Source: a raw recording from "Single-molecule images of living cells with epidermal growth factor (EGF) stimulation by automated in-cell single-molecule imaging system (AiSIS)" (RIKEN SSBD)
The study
The group built a microscope that finds, focuses and images cells automatically, with a robot adding EGF or mock solution. In their paper on it, serum-starved CHO-K1 (Chinese hamster ovary) cells expressing human EGF receptor tagged with GFP were filmed in 96-well plates.

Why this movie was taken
It is one of 33 available one-per-well movies from the inner 60 wells of a plate, collected to record receptors at single-molecule level across many wells. This well's treatment (EGF dose or mock) and the time since addition are unknown; no addition is recorded during the movie. Wells are not known to be replicates. Grey is EGFR-GFP (inferred) in the basal plasma membrane, seen by TIRF with 488 nm light. A spot can be one receptor, a cluster or unresolved neighbours. One field, 512 x 512 pixels, 0.072 µm per pixel (37 µm across); 100 consecutive frames, 33 ms apart, 3.3 s in all. Brightness was scaled to 8 bits, so it cannot be compared between movies and the brightest spots may be clipped. Frames were lightly smoothed, with one fixed contrast, no time binning and no photobleaching correction.

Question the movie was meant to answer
How are EGFR-GFP spots distributed in the basal membrane, and how do their positions, brightness and number behave over 3.3 s?

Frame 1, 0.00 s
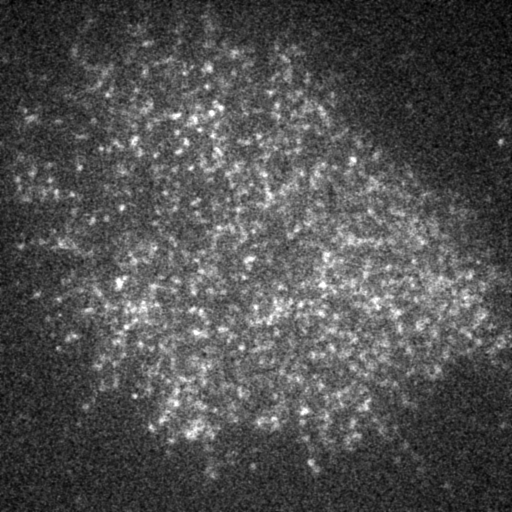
The basal membrane of what appears to be a single spread CHO-K1 cell carries human EGFR-GFP, and TIRF restricts the view to receptors within roughly 100-200 nm of the glass. CHO cells have little or no EGFR of their own (PMC3440385), so signalling would depend largely on the introduced receptor. In other work, EGF binding favours receptor dimers, whose kinase domains phosphorylate each other's tails; these recruit adaptors such as Grb2, and many receptors then slow, cluster and enter clathrin-coated pits. Unliganded receptors also diffuse and form transient dimers. The movie probes this mobility and clustering over 3.3 s, too briefly to follow a whole response.

At this moment the receptors are spread over the whole adherent footprint, dense but uneven. Signal is densest in a band from just below and right of the centre into the right lobe, with smaller crowded patches in the upper part and at the lower margin; the upper-left edge carries less than half the peak signal, as better separated spots. Spot brightness varies widely: dim ones may be single receptors or small oligomers, and the brightest are probably clusters, coated pits or unresolved neighbours. The haze between spots probably combines overlapping and fast-moving receptors with cell background. Uneven closeness to the glass could also create some patchiness. One frame cannot show mobility or whether EGF is bound.

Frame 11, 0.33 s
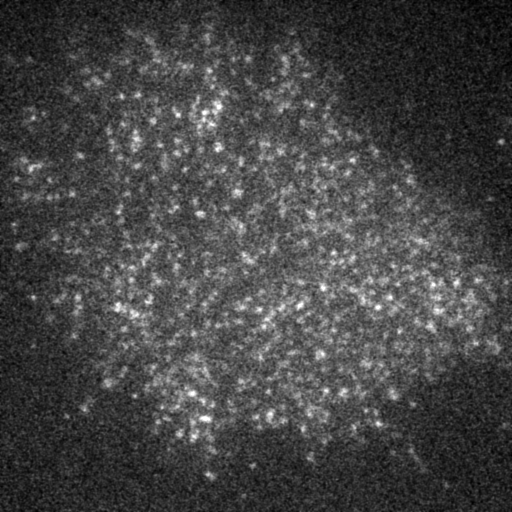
Most EGFR-GFP in the basal membrane is moving laterally, so the fine spot pattern rearranges within 0.33 s while the cell footprint and broad density pattern hold. A lone spot beyond the cell's right margin stays put, probably stuck to the glass, so stage drift does not explain the reshuffling. In resting CHO cells, EGFR-eGFP diffuses at about 0.1 µm²/s (PMC6650801), which predicts about 0.4 µm of travel here; the spread of the spot pattern in this cell fits a similar rate. Where spots are this crowded, their identities are therefore easily lost; blinking, bleaching and chance overlap also make spots come and go.

Some local groupings last longer than their individual spots. A compact group in the upper part of the cell, about 2.5 µm across, persists and stands out slightly more by 0.20-0.33 s, as does a patch below the centre that is about 30% brighter than its surroundings and where spots at times line up in a short row. Receptors are probably confined or held there, by cortical actin, clathrin structures or close adhesion to the glass. Signal over the whole footprint has already fallen by about 14%, probably through bleaching, since the glass-bound spot stays sharp. None of this tells us whether EGF is bound.

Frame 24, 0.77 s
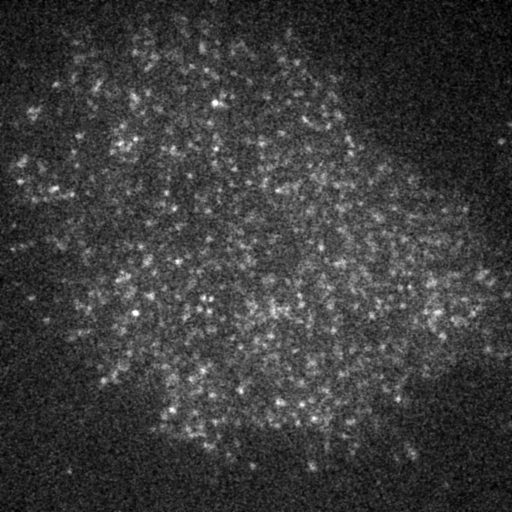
The receptors keep exchanging positions across the basal membrane, but a few sites hold EGFR-GFP for longer. Below the centre, receptors remain in a short oblique row about 3 µm long until 0.70 s, although its individual spots shift and change brightness; by 0.77 s it has loosened into a more diffuse patch, still about 30% brighter than its surroundings. Free diffusion at the rate quoted earlier would blur so narrow a row within this time, so the receptors are probably following something linear, such as an actin bundle, an elongated adhesion or a membrane fold.

The compact upper group breaks up: by about 0.53 s it has thinned to essentially one bright spot, with a faint neighbour by 0.77 s. Its excess over the surrounding membrane drops by roughly two thirds while the cell as a whole dims by less than a fifth, so bleaching alone does not explain it. Receptors probably dispersed, or that patch of membrane moved away from the glass; coalescence is possible but cannot be shown.

Signal also falls over the whole footprint, spots and haze together, to about 70% of its starting level, supporting the earlier suggestion of bleaching. Endocytosis would hardly remove receptors this widely in under half a second, and the cell outline and the glass-bound spot hold.

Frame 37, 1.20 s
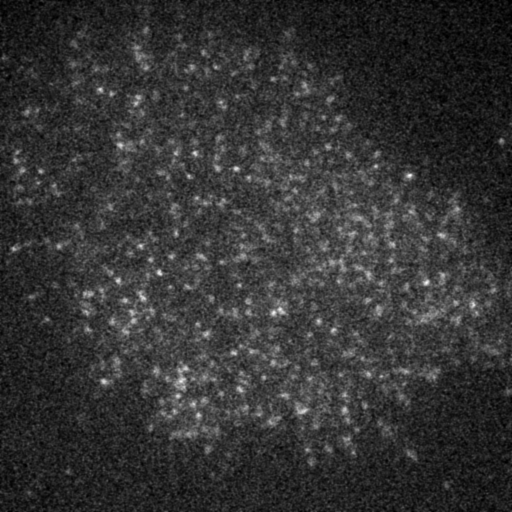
EGFR-GFP keeps mixing across the basal membrane, yet the site below the centre holds receptors again, so the loosening at 0.77 s was temporary. Receptors form an oblique row there from 0.90 to 1.13 s, with changing individual spots, and by 1.20 s the brightest signal is a close pair. Repeated alignment at one place favours a lasting linear structure that briefly slows or guides passing receptors, though chance alignment in this crowded membrane could contribute. The pair may be receptors meeting or unresolved neighbours; this does not demonstrate dimerisation.

Elsewhere, most groupings are short-lived. A four-spot cluster left of that row breaks up between 0.83 and 0.90 s, yet one spot at its place stays within about 0.1 µm throughout, so at least one receptor or small cluster is truly held. The bright upper spot has given way to a fainter one, by movement or bleaching. A string of receptors at the left margin persists, probably on a thin protrusion or retraction fibre. Signal over the footprint falls by about another 15%, to roughly 60% of the start, while the outline holds, consistent with continued bleaching.

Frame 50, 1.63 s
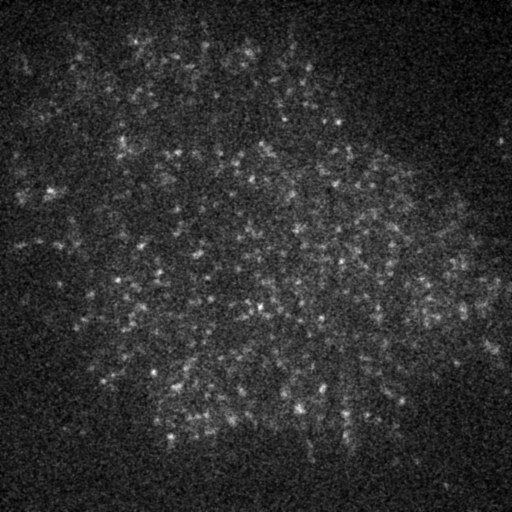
A minority of EGFR-GFP is held nearly immobile while the rest keeps mixing. Two sites in the left half of the cell keep a bright spot within about 0.15 µm from 1.20 to 1.63 s. One site near the lower margin also stays occupied, brightest around 1.50-1.63 s, but its spot wanders by about 0.3-0.4 µm, so it is loosely confined rather than fixed. Free receptors should have travelled about 0.4 µm and rarely return, so the left-hand sites probably trap EGFR, perhaps at clathrin structures, cortical actin or cell-glass contacts. In other cells, single EGFRs switch between free, confined and immobile states, and immobile ones gather in coated pits even without ligand (PMC4648588). Flicker could be blinking, noise or receptor exchange.

Below the centre, the close pair does not last. Receptors form a loose arc by 1.40 s, a broader cluster several micrometres wide at 1.50 s, then one bright spot with fainter neighbours. This weakens the earlier linear-structure reading: a patch of slowed diffusion, or chance crowding, fits equally well.

At the left margin, scattered receptors give way to two compact groups, one bright by 1.57 s; local trapping is possible. Overall signal has now fallen to about 55% of its starting level, consistent with continued bleaching.

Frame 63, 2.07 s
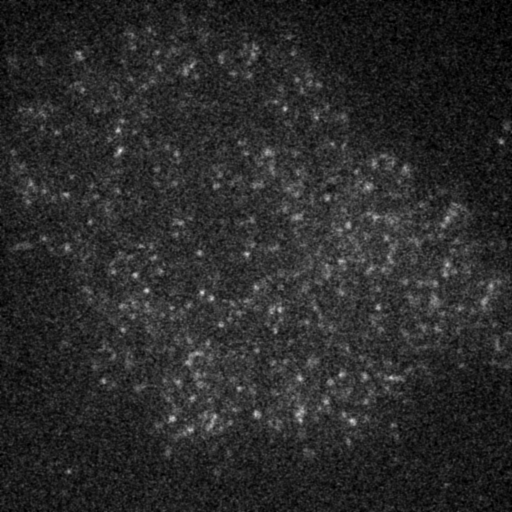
A small immobile fraction of EGFR-GFP now stands out more clearly against receptors that keep mixing. Just left of the site below the centre, one spot already held before keeps its position to 2.07 s; a second appears about 0.7 µm away by 1.87 s, and both then stay put. That separation is far too large for a dimer, so these are probably two neighbouring traps, such as clathrin structures or actin-bounded pockets. Left of centre, a bright spot settles at about 1.67 s and stays within 0.1-0.15 µm. Another spot, held farther left until then, vanishes at about 1.80 s within three frames, by bleaching or release. At the lower margin, the earlier site remains occupied but its spot shifts by about 0.3 µm after 1.87 s, suggesting loose confinement or exchange between receptors rather than rigid anchoring.

The site below the centre again gains receptors, as a broken row at 1.87 s and one bright spot at 2.00 s, gone by 2.07 s. Its signal now exceeds the surroundings by only about 15%, against 30% at the start, so any slowed passage there is weakening.

The bright left-margin group lasts until about 1.87 s, then disperses or bleaches. Signal falls to a little under half its starting level, while the footprint holds.

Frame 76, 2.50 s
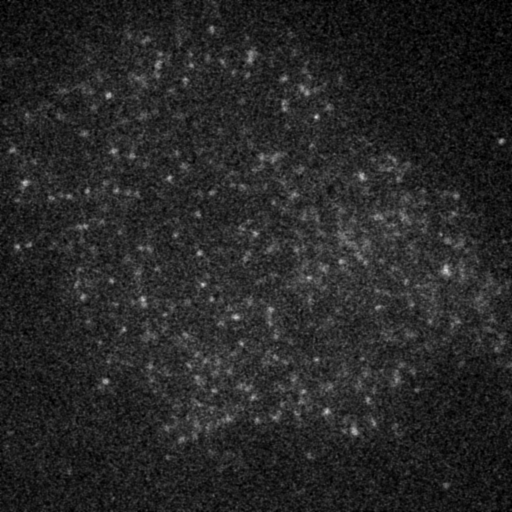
A few EGFR-GFP spots now show true immobilisation, while a nearby trap proves temporary. Left of centre, the spot that settled at about 1.67 s stays within about 0.1 µm from 2.07 to 2.50 s, although its brightness varies. A freely diffusing receptor would probably have wandered about 0.4 µm, so this one is probably tethered to the cortex, a clathrin structure or a cell-glass contact. About 2 µm away a fainter spot is held just as firmly. In other cells EGFR's immobile state lasts about a second on average (PMC4648588), so arrests of this length are expected with or without EGF.

Of the neighbouring pair described earlier, one spot holds until about 2.27 s. Its site is then empty, and by 2.50 s a spot lies roughly 0.6 µm away; this could be the released receptor or a new arrival. The other site still carries a spot.

Below the centre, receptors occupy a short, elongated group throughout, changing from an arc to a narrow column. About 2.5 µm to its left, a loose row gives way to one bright spot by 2.50 s. By 2.40 s, however, the site below the centre is no brighter than its surroundings, so lasting confinement there is no longer supported. Signal falls further, to about 40% of the start, within an unchanged footprint, consistent with bleaching.

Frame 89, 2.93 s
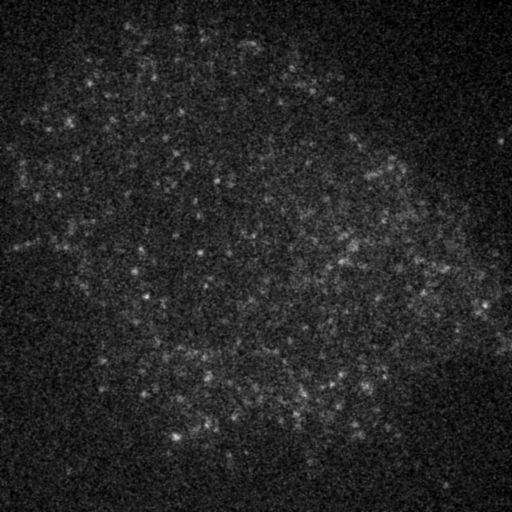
EGFR-GFP now traces linear arrangements as well as point-like traps. Right of centre, receptors line up obliquely from about 2.63 s; at 2.73 s a broken row spans roughly 9 µm, its lower end near the site below the centre. A shorter stretch of about 4 µm then stays in place to 2.93 s; of two of its spots that are themselves held, one lasts to about 2.87 s and the other to the end of this interval, while fainter signal between them changes. A weaker excess lay along the same line at about 1.33-1.83 s, which revives the linear-structure reading weakened earlier: a stress fibre, elongated adhesion or membrane fold could slow receptors or bring membrane closer to the glass, though chance alignment with a few trapped spots is not excluded. At the lower edge, receptors trace a curved line about 7 µm long at 2.53 s that breaks up by about 2.7 s. At the left margin, the thin streak of receptors is still there, as expected of the suggested retraction fibre.

The immobilised spot left of centre keeps its position to 2.93 s, brightest around 2.73-2.87 s. Lower down, another spot reappears at one site from 2.73 to 2.87 s, dimming in between, then nearly disappears, suggesting a brief stop, blinking or exchange. Most other receptors keep mixing within the same footprint, slightly dimmer overall, consistent with bleaching.

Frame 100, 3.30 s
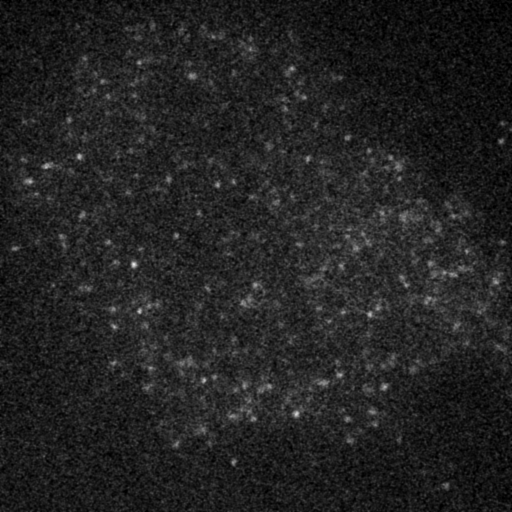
EGFR-GFP now shows both short and lasting arrests while most receptors keep mixing. The long-held spot left of centre keeps its place to about 3.13 s, dims, and is gone by 3.20 s, after about 1.5 s at one site. Another, farther left and lower, vacates its site between 3.17 and 3.30 s. Release or bleaching fits both. A fainter spot about 2 µm from the first stays put to the end, apart from flicker, so it is probably tethered. Near the base of the right lobe, one site has carried a spot within about 0.1 µm for nearly the whole movie, the most persistent trap in this cell. Toward the lower margin, two sites about 1 µm apart keep recurring spots, suggesting separate traps rather than one complex.

Just below the centre, a compact bright spot appears at 3.00 s and becomes a loose group by 3.30 s. It lies about 2 µm from the patch that was crowded early on, and that patch is no longer brighter than its surroundings, so a fixed zone of slowed diffusion is not supported. The oblique row to its right loosens, so the linear reading remains unproven.

The footprint holds to the end, with signal at about 35% of its starting level. Transient trapping is clear; EGF binding and dimerisation remain undetermined.

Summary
CHO-K1 cells have little EGFR of their own, so the introduced human EGFR-GFP would carry most EGF sensing here. In other work, ligand-bound receptors dimerise, phosphorylate each other's tails, then often slow and enter clathrin-coated pits. This movie shows only where receptors sit and move in the basal membrane.

At 0.00 s receptors crowd the whole adherent footprint, densest from just below and right of the centre into the right lobe. By 0.33 s most have exchanged positions, consistent with lateral diffusion at about 0.1 µm²/s, the rate known for EGFR-eGFP in CHO cells (PMC6650801), while the footprint holds. A compact upper group breaks up between 0.40 and 1.00 s, faster than bleaching explains. Receptors below the centre gather and loosen repeatedly, but that patch fades from about 30% above its surroundings to none by 2.40 s. A minority is held from early on: one spot stays left of the below-centre site from 0.07 to 2.57 s, one left of centre from about 1.67 to 3.13 s, and a site near the right lobe is occupied for nearly all 3.3 s. A row right of centre at 2.63-2.93 s later loosens. Signal falls steadily to about 35% of its start, probably mainly through bleaching: a spot stuck to the glass outside the cell stays sharp and fairly bright, arguing against focus loss.

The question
The movie answers much of it. Distribution is clear: receptors cover the footprint unevenly (0.00 s), and signal at 3.30 s is highest right of centre. Most positions reshuffle within about 0.3 s, while a visible minority stays: at least a dozen spots hold for a second or more in the second half, which free diffusion at 0.1 µm²/s would not produce. Brightness varies between spots and flickers at held sites, which could be blinking, noise or receptor exchange; neighbouring frames share some signal, so single-frame changes are blurred. Spots above one fixed brightness fall from about 900 to 400, and haze falls more than the bright spots do, so much of the early haze was probably overlapping receptors. Early crowding merges spots and prevents reliable tracking, and later thinning makes immobile receptors easier to notice, so their fraction cannot be said to rise. Exact diffusion rates, oligomer size, EGF binding and internalisation remain unresolved.

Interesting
1. Some spots are held for 1 to 3 s, longer than the roughly one second average of EGFR's immobile state in other cells (PMC4648588). Left of centre, one faint spot holds within 0.1 µm from about 1.67 to 3.30 s; a second, about 2 µm away, wanders by up to 0.3 µm from 2.40 s and lapses briefly at 3.20 s. They could be receptors in clathrin structures, on cortical actin or at adhesions. Immobility of the first is fairly sure; the cause is not, and ligand is not required. Test with two-colour TIRF using clathrin, actin and paxillin markers, with latrunculin or clathrin knockdown.

2. Receptors occupy the same thin streak at the left margin throughout, at about twice the surrounding signal. This could be a retraction fibre or filopodium that confines them; in other cells, EGF-activated EGFR travels inward along filopodia with actin retrograde flow (cited in PMC2518865). At the few micrometres per minute of such flow, it would move only about 0.1-0.2 µm here, too little to judge. Moderately sure of the site, unsure of the structure. Test with membrane and actin labels, and longer tracking with and without EGF.

3. The right half keeps more diffuse signal than the upper left. The right lobe fades in the same proportion as the centre, to about 38%, so it was denser from the start or closer to the glass, with no sign of replenishment; uneven illumination is a strong alternative. Low confidence. Test with an illumination map, a uniform membrane dye and regional FRAP.

